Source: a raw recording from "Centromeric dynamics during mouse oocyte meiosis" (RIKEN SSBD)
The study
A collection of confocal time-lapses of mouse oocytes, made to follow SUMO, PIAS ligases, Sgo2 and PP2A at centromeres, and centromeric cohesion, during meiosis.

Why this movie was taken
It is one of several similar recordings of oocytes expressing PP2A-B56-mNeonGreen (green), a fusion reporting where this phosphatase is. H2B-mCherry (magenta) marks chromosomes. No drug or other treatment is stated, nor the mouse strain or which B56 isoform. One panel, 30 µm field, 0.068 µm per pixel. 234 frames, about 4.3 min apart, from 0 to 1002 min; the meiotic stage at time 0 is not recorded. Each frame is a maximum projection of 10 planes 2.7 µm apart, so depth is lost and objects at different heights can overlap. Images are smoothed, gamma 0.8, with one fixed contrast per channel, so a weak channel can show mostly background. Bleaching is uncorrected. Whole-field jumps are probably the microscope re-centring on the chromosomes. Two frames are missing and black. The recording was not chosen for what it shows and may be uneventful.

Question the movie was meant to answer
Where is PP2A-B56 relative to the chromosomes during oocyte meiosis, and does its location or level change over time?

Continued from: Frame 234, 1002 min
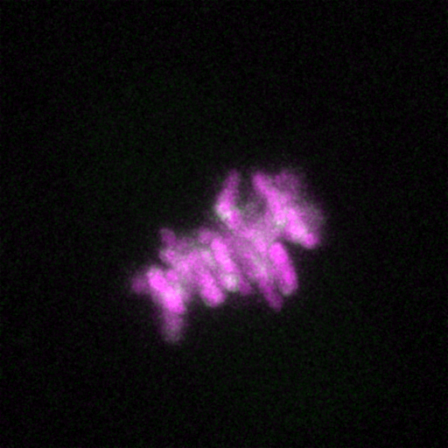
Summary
The oocyte resumes meiosis, separates homologues, then holds sister chromatids together in a second metaphase. At 0 min chromatin surrounds a probable nucleolus; probable nuclear envelope breakdown follows at 26–30 min. Condensing bivalents spread apart, probably over a growing microtubule mass, and 20 bodies are countable by 155 min. PP2A-B56 foci appear on a few bivalents from about 90 min and on nearly all by 194 min. The bivalents form a belt by 258 min and stretch between presumed poles from 301 min, chiasmata resisting the pull. The plate stays imperfect until anaphase I begins at about 434 min, when some 20 bodies become 35–40, as when separase cleaves arm cohesin. PP2A-B56 then concentrates between the sets, falls on the chromosomes, and narrows with the presumed furrow by 473 min. Chromosomes remain condensed, scatter as dyads by 516 min and form a plate by 581 min while PP2A-B56 returns to them. No sisters separate by 1002 min, as expected of metaphase II arrest, though individual dyads seem to leave and rejoin the plate. From other work, Sgo2-bound PP2A-B56 protects pericentromeric cohesin; the movie is compatible with this but does not test it.

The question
The movie answers largely yes for both location and apparent level. PP2A-B56 is excluded from the prophase nucleus and undetectable as foci at 77 min. Foci mark about four bivalents at 90–99 min, half by 125–138 min and 17 of 18 at 194 min, mostly facing the centre of the set, and sit at opposed bivalent tips from 301 min. They are still present on newly separated dyads at 434 min. At anaphase I most signal lies between the chromosome sets. In meiosis II it covers whole chromosomes, with brighter patches often near rod middles. The signal on chromosomes, relative to H2B-mCherry, rises from about 0.03 at 64–90 min to 0.22 at 430 min, falls to 0.10–0.13 at 464–499 min, and climbs to 0.35 by 700 min and 0.43 at 1002 min, while the cytoplasm stays dim. Two sister recordings show the same first rise and the fall at anaphase; only one of them shows the second rise. These are display intensities from tagged protein whose synthesis may continue, so they do not give amounts of endogenous phosphatase. No centromere marker is present, and a protected residue at anaphase I may be below detection.

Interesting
1. PP2A-B56 leaves the chromosomes and fills the anaphase I gap, then forms a cup at 473 min and a bright-rimmed presumed midbody. In other cells a KIF4A–PP2A-B56 complex regulates the central spindle (PMC7108865); it might do so here during polar body extrusion. The accumulation is certain and recurs in two sister recordings; its structure is probable and its function a guess. Label microtubules and membrane, compare free mNeonGreen and endogenous B56, and acutely inhibit PP2A-B56 at anaphase onset.

2. Diffuse PP2A-B56 pools flank the chromosomes and move apart, from about 11 µm at 241 min to 17 µm at 258 min and 25 µm by 344 min. They could mark acentriolar poles, where the phosphatase might regulate spindle assembly. I am moderately sure of the location. Co-image pericentrin and tubulin, and test whether depolymerising microtubules disperses the pools.

3. After anaphase I the chromosomal signal not only recovers but reaches twice its metaphase I level relative to H2B, spread along arms, while dyads appear to leave and rejoin the plate (774, 925 min). The rise is clear; overexpression could cause it. The excursions are less certain, because tilt can mimic them and other mouse eggs keep stable positions in metaphase II (PMC6680117). Image endogenous B56 with Sgo2 and a centromere marker, and track kinetochores in 3D with and without Aurora B/C inhibition or B56 lacking BubR1 binding.

